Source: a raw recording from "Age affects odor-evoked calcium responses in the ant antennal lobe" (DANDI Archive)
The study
The authors image odour-evoked calcium signals in the antennal lobe of living clonal raider ants (Ooceraea biroi), asking whether odour coding differs between young, nurse-like ants (about two weeks) and older, forager-like ants (about two months). Stimuli are five general odorants, two alarm pheromones or paraffin oil solvent.

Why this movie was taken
It is one of many trials in that comparison, not selected for its content. A 20-day-old worker receives 48% ethanol, triggered from 2.4 to 7.4 s. GCaMP6s reports calcium in Orco-positive olfactory sensory axons in the glomeruli. Two-photon imaging, right antennal lobe; up is lateral, right is anterior. Top row: mean of 4 planes 25-70 µm deep; bottom: 4 planes 85-130 µm deep; glomeruli elsewhere are missed. Left: fluorescence, contrast set per row. Right: dF/F against the first 3 volumes (dark grey none, brighter a rise, black a fall). 40 volumes, 1.21 s apart, 0-47.18 s; 0.385 µm per pixel. Planes were aligned in x and y only; depth shifts can cause flicker or mottling, and bleaching slow dimming.

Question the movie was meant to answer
Does calcium in the sensory axons change around the ethanol stimulus in this young ant and, if so, where, when and for how long, as distinct from movement or bleaching?

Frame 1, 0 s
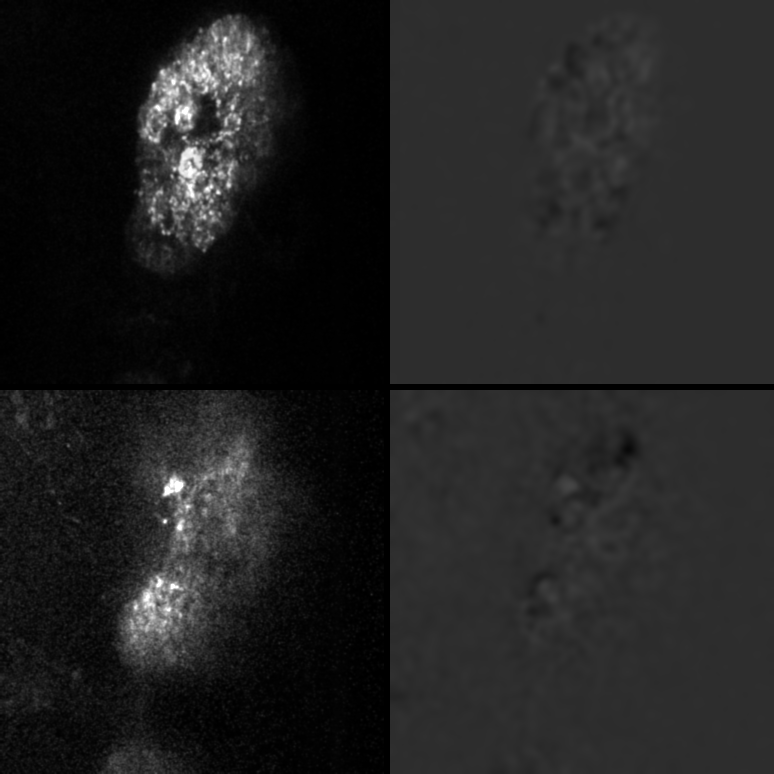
The ant's odour-sensing neurons are at rest here, before ethanol arrives. Their cell bodies lie in the antenna, out of view; their axons run into the antennal lobe and end in glomeruli, small knots of synapses where sensory axons contact local and projection neurons. In ants, as in other insects, neurons sharing an odorant receptor generally converge on one glomerulus. Each receptor pairs with Orco to form a cation channel, so an effective odorant depolarizes the neuron, spikes reach the terminals and calcium enters there, which GCaMP6s reports.

In the shallow planes, Orco-positive terminals fill an oval, finely granular neuropil, with a few especially bright clumps. The dark gaps among them lack labelled axons and may hold tracheae or other cells. Deeper, labelled axons form a second dense posterior-medial mass and brighter patches further lateral. These differences in resting brightness could reflect axon density, GCaMP level or resting calcium, so they do not show which glomeruli are active.

The dF/F is near zero with faint paired light and dark mottling, as small tissue shifts would give; this volume also helps define the baseline. The test is whether ethanol raises calcium in discrete glomeruli, with timing tied to the stimulus.

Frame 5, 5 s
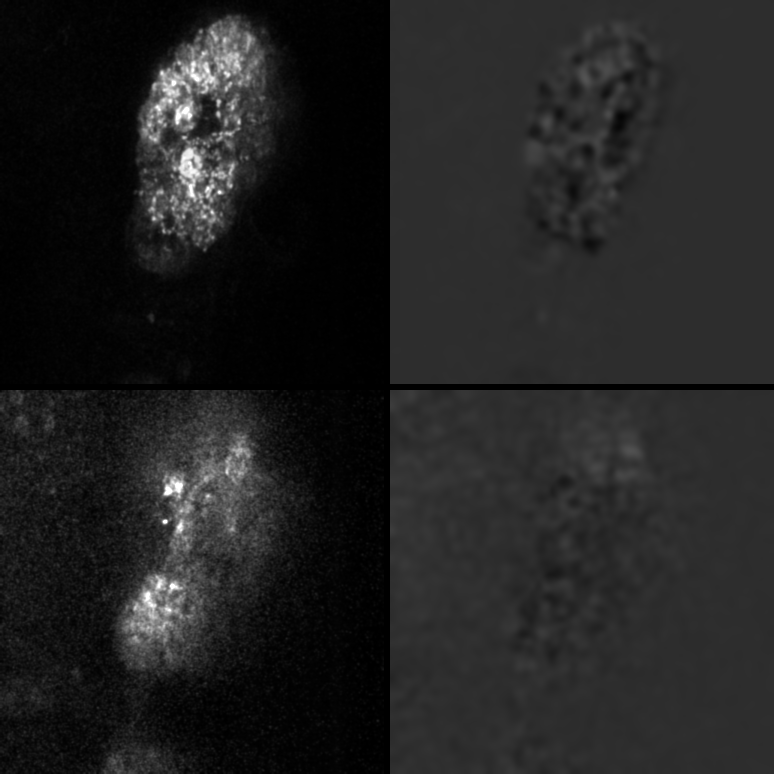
About 2.4 s into the ethanol trigger, one group of sensory terminals may be starting to respond. A compact, glomerulus-sized patch on the posterior edge of the shallow neuropil has risen as a unit, about 18% above baseline and more than any other area of similar size sampled. It lacks the paired light and dark spots a shifted structure would leave, so calcium entering terminals as odour reaches the antenna is plausible, though one volume cannot show it. Elsewhere the Orco-positive axons carry interleaved small rises and falls. That mottling was already strong at 1.2 s, before the trigger, so tissue movement explains it better than odour. A bright clump that was ring-like at rest now looks filled in, and a small spot has appeared medial to the lobe, both suggesting a slight depth shift.

A second candidate is a deep lateral-anterior glomerulus-like patch, brighter from 2.4 s through 5 s. However, it was below baseline at 0 s and near it at 1.2 s, so its rise began before ethanol, and its outline has sharpened. It is probably moving into focus, although a weak calcium rise on top cannot be excluded. Ethanol may activate few of the receptors sampled here, or its effect may still be developing.

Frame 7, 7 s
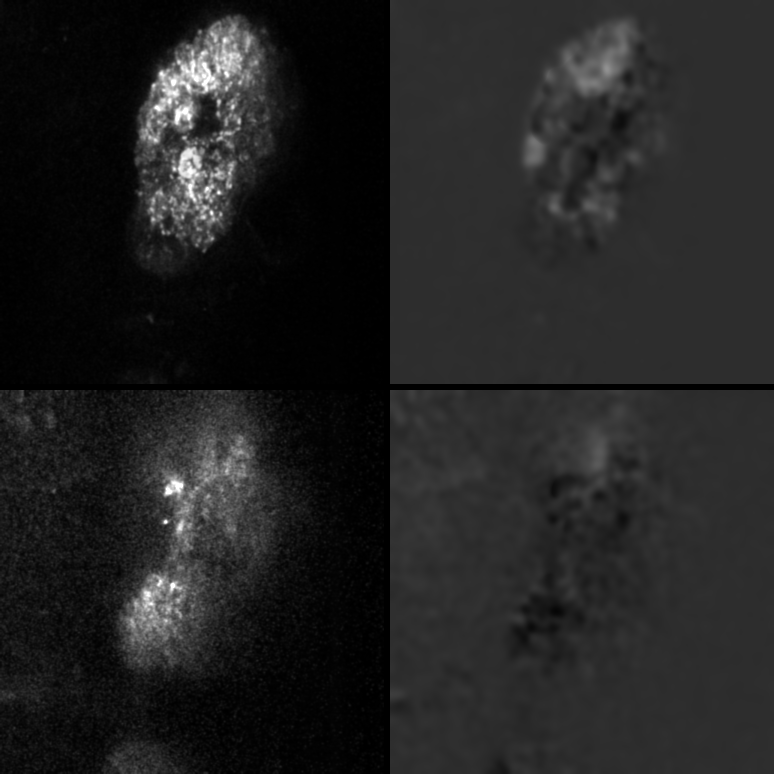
Some sensory terminals are now taking up calcium, probably in response to ethanol. By 6 s, a broad lateral region of the shallow neuropil, roughly 30 µm across, and the posterior-edge patch, about 11 µm across and so glomerulus-sized, brighten as units. Both climb further by 7 s, just before the trigger ends, to about 27% and 69% above baseline. Smaller medial patches strengthen by 7 s.

The lateral region probably spans several glomeruli, suggesting that ethanol drives several receptor types, while the mottled centre does not join in. The lag after the trigger probably includes odour travel to the antenna as well as GCaMP6s rise time. A depth shift could contribute, because the central clump looks a little more ring-like again from 6 s. But at 1.2 s, before ethanol, that clump was even more ring-like and neither area was raised, so movement alone explains these rises poorly.

Deeper, the lateral-anterior candidate has faded, while a diffuse patch just posterior to it, beneath the shallow lateral region, brightens from 6 s. It may be the same active glomeruli extending downward, or their blurred light. The posterior-medial mass instead darkens irregularly, by about 9% at 7 s, which favours movement over odour-evoked inhibition.

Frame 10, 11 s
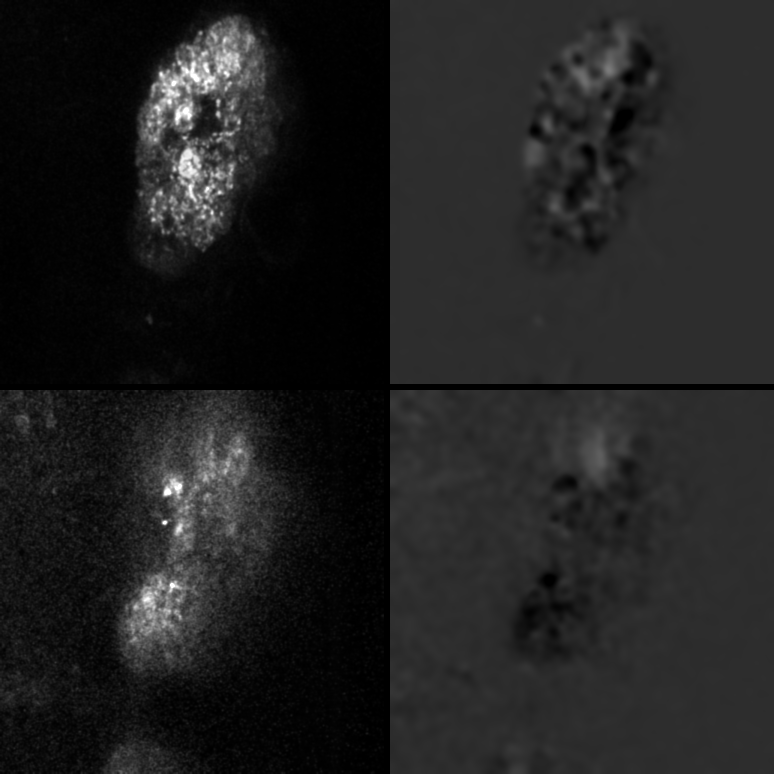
The ethanol response in the sensory terminals is subsiding, but it outlasts the trigger. In the shallow planes, the posterior-edge glomerulus and the lateral region are still elevated at 8 s, about 50% and 24% above baseline, then fall to about half their peaks by 11 s. With the odour cut off, receptor drive should fall and the terminals should pump out calcium. Lingering ethanol and the slow decay of GCaMP6s would both stretch the tail. In carpenter ants, calcium in the projection neurons downstream also usually returns to baseline over several seconds (PMC2841603).

The posterior glomerulus keeps its compact outline as it dims, whereas the lateral region breaks up among dark spots. The ring-like clump has also filled in again, so a depth shift may exaggerate the lateral decline.

Deeper, the lateral patch is strongest at 8 s, about 39% above baseline, then fades alongside the shallow lateral region it lies beneath, to about 24% at 11 s. It remains diffuse rather than sharpening into axons, which fits active glomeruli extending downward, or their blurred light, better than refocusing. The irregular darkening of the posterior-medial mass still fits movement or bleaching better than inhibition.

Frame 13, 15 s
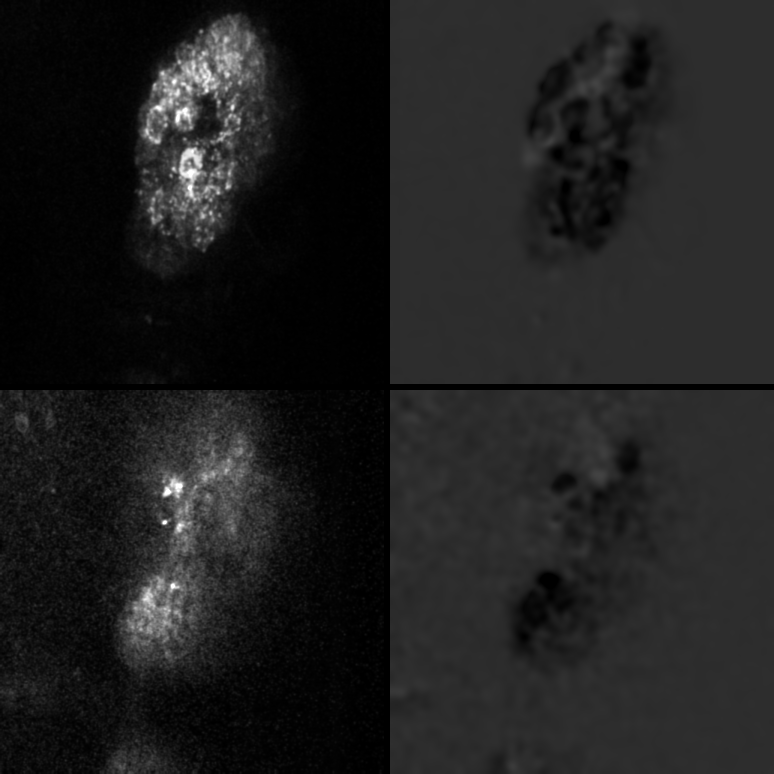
The ethanol response in the sensory terminals is nearly over, about 7 s after the trigger ended. The posterior-edge glomerulus stays compact and above baseline through 13 s, then is only faint at 15 s. The lateral region shrinks to a weak strip, and the deep patch beneath it fades to a trace. Their decline together fits one set of active terminals clearing calcium as receptor drive stops, although the deep lateral axons also change texture from 12 s, so part of that loss is probably focus.

The abrupt darkening across the rest of the shallow neuropil at 15 s is better explained by movement in depth than by inhibition. It appears within one volume, and at the same time the central clump becomes ring-like again and another ring comes into view near the posterior edge. That shift may also hasten the posterior glomerulus's apparent fall, so its true decay could be slower. Bleaching alone would be more gradual; some true calcium decrease cannot be excluded.

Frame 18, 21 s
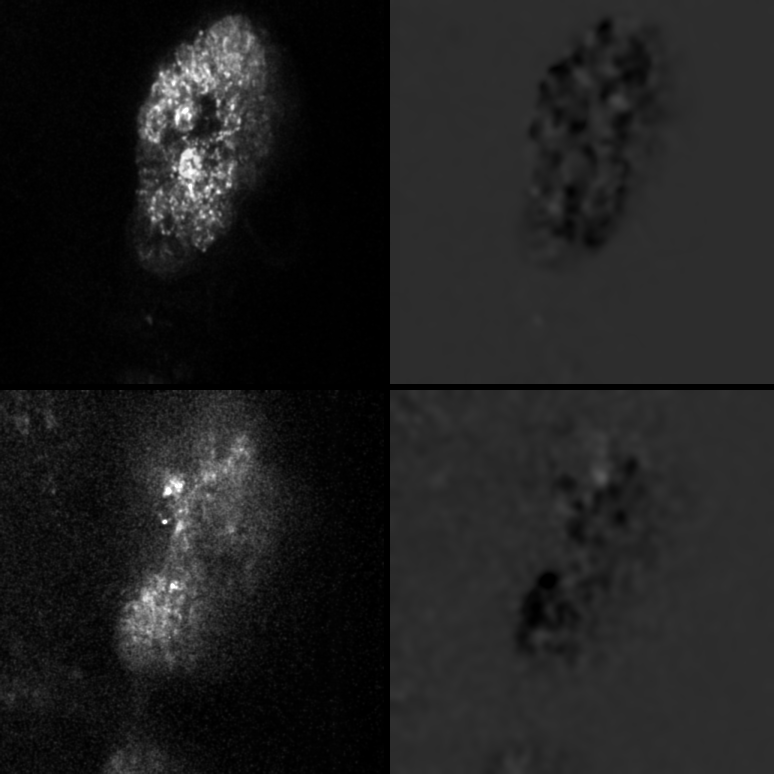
The ethanol response in the sensory terminals now appears to be over. The posterior-edge glomerulus, still faint at 16 s, merges with the background by 17 s, about 10 s after the trigger ended. By 21 s the central clump has filled in again, much as it looked at 13 s when this glomerulus was still about 28% above baseline, yet the glomerulus does not brighten again. Its fall is therefore probably a real loss of calcium, not just the depth shift I suspected at 15 s.

The wider shallow darkening deepens medially at 17 to 18 s, then eases into fine mottling by 21 s as the ring-like structures fill in. Bleaching would not reverse, so movement in depth best explains most of it; the remaining deficit may include some bleaching.

Deeper, the lateral patch is nearly absent at 17 to 19 s, and a small bright spot appears at 21 s as the axons there sharpen, so refocusing is likelier than renewed activity. The posterior-medial mass stays unevenly dark, with no sign of odour timing.

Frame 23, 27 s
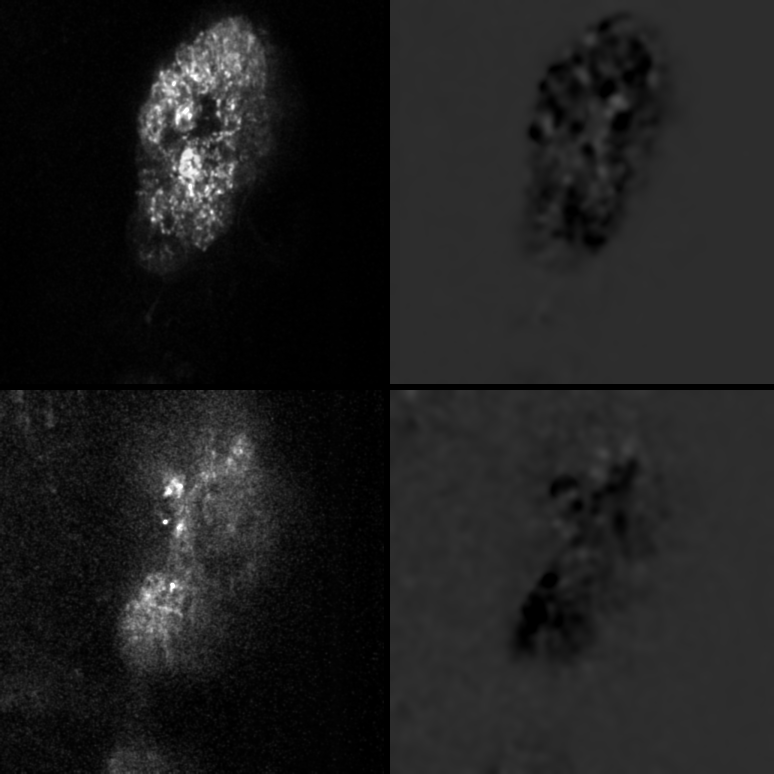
The sensory terminals stay without an odour response about 20 s after the trigger ended. The posterior-edge glomerulus and the lateral region do not brighten again, so the earlier rise remains a single transient, with no visible delayed or rebound activity.

The deep lateral spot seen at 21 s lasts through 22 s and is nearly gone by 23 s. Only small traces return from 24 s, lying against dark spots, which supports my refocusing explanation.

In both depth ranges, the labelled axons instead show a patchy loss of signal. Shallow mottling coarsens from 24 s, and a dark crescent develops around a deep bright clump that itself stays visible, as a slight displacement would produce. The posterior-medial mass darkens further, mainly along its posterior side, while its fine texture changes. Slow depth drift plus some bleaching probably explains this. Lasting presynaptic inhibition by local neurons could lower terminal calcium, but should not redraw texture; a small contribution cannot be excluded.

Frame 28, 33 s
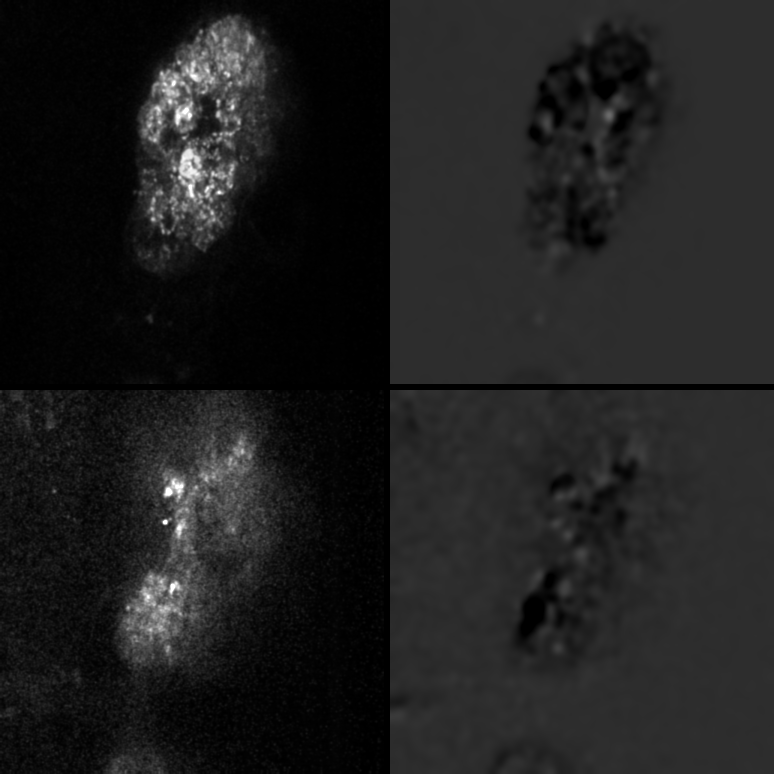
The sensory terminals remain without an odour response 26 s after the trigger ended: neither the posterior-edge glomerulus nor the lateral region rises again.

What changes is the pattern of apparent loss, mostly as movement would produce. Deeper, the dark crescent beside the bright clump fades by 29 to 30 s and returns at 33 s, while the clump itself stays bright. The posterior-medial mass regains signal over much of its centre and gains small bright spots, leaving a compact deficit along its posterior side. Bleaching cannot reverse like this, so it probably contributes less there than I suggested at 27 s. A faint ring also outlines a structure medial to the lobe at 33 s, consistent with tissue displacement.

In the shallow planes, a rounded, glomerulus-sized area at the lateral-anterior end now stands out as dark. It belongs to the region that responded to ethanol, but it has been sinking slowly since about 18 s, reaching roughly 15% below baseline by 29 s, only slightly more than the 12% loss across the lobe. So gradual a fall, shared with the rest of the neuropil, fits bleaching and focus drift better than inhibition confined to one glomerulus.

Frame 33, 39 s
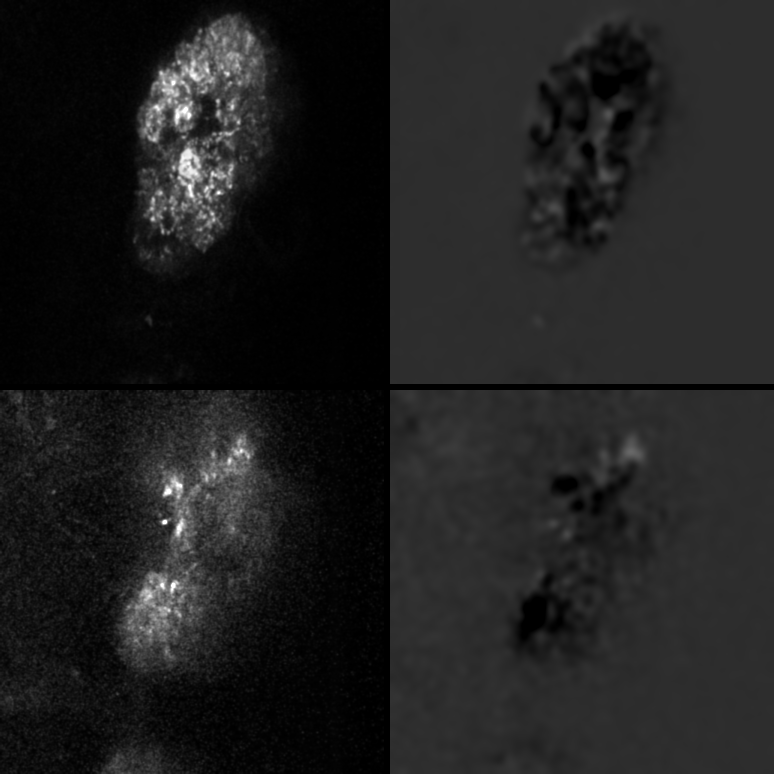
The sensory terminals still show no clear odour response 32 s after the trigger ended, but one deep group of axons at the lateral-anterior tip brightens. It rises gradually from 35 s, is strongest at 38 s and persists at 39 s. Spontaneous firing in those neurons could raise terminal calcium this way. However, the axons also sharpen, their immediate neighbours darken, and the bright clump nearby dims at 38 to 39 s, so a depth shift bringing some axons into focus and others out is likelier. The early lateral-anterior rise, which began before ethanol, lay in much the same region; its return without odour strengthens the case that it too was movement.

In the shallow planes, the lateral-anterior deficit persists and becomes more irregular, while curved dark bands form along the posterior edge and fine bright grains appear posterior-medially among dark spots. Displaced axon clusters would produce this pattern; inhibition would be expected to dim whole glomeruli more evenly. The deep posterior-medial deficit remains, so some bleaching there is possible.

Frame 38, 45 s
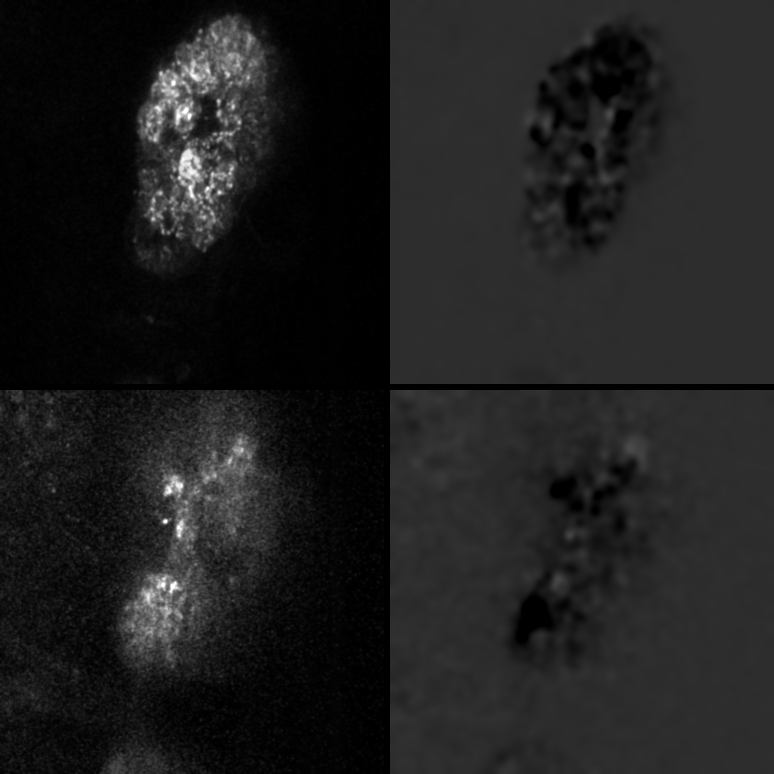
The sensory terminals remain without an odour response 38 s after the trigger ended: neither the shallow posterior-edge glomerulus nor the lateral region rises again.

The deep lateral-anterior axons brighten a little more until 41 s, then fade to a weak trace by 45 s. A rise and fall over about 10 s could be a spontaneous calcium transient, so the time course alone does not exclude one. But the axons just posterior and medial to them stay dark and lose definition by 45 s, which still favours slow movement through focus.

The deep posterior-medial deficit persists as small pale patches appear along its borders, as displaced axon clusters would produce; bleaching may add to the loss. In the shallow planes, curved dark bands at the posterior edge break into spots and the lateral darkening spreads at 45 s, again without glomerular outlines.

The early posterior-edge and lateral transients therefore both remain strong candidates for an ethanol response: they rose together after the trigger, peaked as it ended and fell together, and nothing since has repeated them. This trial alone, without a solvent comparison, cannot prove that ethanol caused either.

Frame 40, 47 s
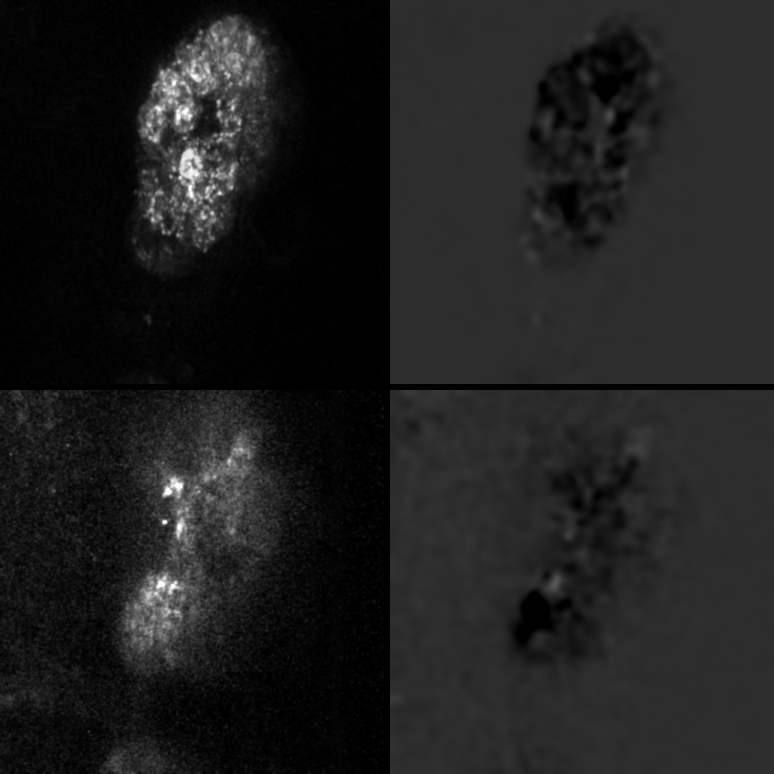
The sensory terminals end the trial without a renewed odour response: about 40 s after the trigger ended, neither the shallow posterior-edge glomerulus nor the lateral region rises above baseline.

The clearest change is in the deep lateral clump, whose axons sat well below baseline at 45 s and recover part of their signal by 47 s as the clump brightens, remaining roughly 15% down. Terminal calcium could rise this fast, but the signal only returns toward baseline, and a small spot medial to the lobe brightens too, so movement through focus is likelier. The lateral-anterior axons keep only their weak trace.

The compact posterior-medial deficit and the patchy shallow lateral loss persist. Depth drift with some bleaching probably explains both, though the steadiness of the deep deficit leaves a lasting calcium fall possible.

Overall, this young ant shows a probable ethanol response in at least two places: the posterior-edge glomerulus, from about 5 s to 16 s, and a broader lateral group of glomeruli, from about 6 s to 13 s, with a deep patch beneath. In another ethanol trial of the same ant all three sites rose at about the same time; in an ethylpyrazine trial none rose comparably.

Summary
Odour-sensing neurons carry receptor signals from the antenna along axons into antennal-lobe glomeruli. An effective odorant opens receptor-Orco channels, spikes reach the terminals, and calcium enters there, which GCaMP6s reports. At 0 s the terminals are at rest; until 4 s they show mainly movement mottling. A compact posterior-edge glomerulus begins to brighten at 5 s, about 2.4 s after trigger onset, and by 6 s a broader lateral region joins it. At 7 s they peak, about 69% and 27% above baseline. Both fall to about half their peaks by 11 s, after the trigger ends, as does a deep lateral patch beneath them that peaks at 8 s. The lateral rise is nearly gone by 15 s; the posterior glomerulus is faint at 15-16 s and gone by 17 s, as expected if receptor drive ends and terminals clear calcium.

Later changes are mostly patchy losses and refocusing, probably depth drift with some bleaching. A deep lateral-anterior rise at 35-41 s is probably movement, and a deep posterior-medial deficit persists to 47 s. No renewed odour response appears.

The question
Probably yes. Calcium rises in one posterior-edge glomerulus, from 5 to 16 s, and in a lateral region that probably spans several glomeruli, from 6 to 13 s, with a deep patch below. The 7-13 s frames show it best. Focus also shifted, but focus alone explains these transients poorly: the central clump at 39 s resembles its filled-in 11 s form, yet neither rise returns. A second ethanol trial in this ant raised the same three sites at about the same time, whereas an ethylpyrazine trial did not, which argues against an effect of odour delivery itself. Of two other young ants given ethanol, one showed a clear lateral rise and one very little. No solvent trial was compared, so a solvent or airflow contribution is unlikely but not excluded, and unsampled glomeruli could have responded.

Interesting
1. The posterior-edge signal outlasts the trigger by about 8 s. Lingering ethanol, continued receptor firing, slow calcium clearance or slow GCaMP6s decay could explain it. In flies, a 5 s odour also recruits intracellular calcium stores in these terminals (PMC3226658), which might prolong the signal. I am fairly confident in the tail, but not in its cause. Photoionization measurements at the antenna, recordings from sensilla, varied pulse lengths and blocking store release would separate these.

2. A compact deep posterior-medial deficit is already clear at 17 s and persists at 39 and 47 s. It could reflect lasting presynaptic inhibition or reduced resting activity. But the second ethanol trial raised this mass after the odour, and compact deep losses also develop in the ethylpyrazine trial, so drift and bleaching are likelier; confidence in a calcium fall is low. Solvent trials, a calcium-insensitive marker for depth correction and GABA-receptor blockers would test it.

3. The central clump looks ring-like at 0, 1 and 15 s and more filled at 11 and 39 s. Its sensory axons may form a shell around a core, as in honeybees, where labelled sensory axons stay mainly in the outer part of each glomerulus (PMC4148592), with focus deciding which part is seen. I am moderately confident about focus, less about anatomy. High-resolution stacks with synaptic and projection-neuron labels would test this.

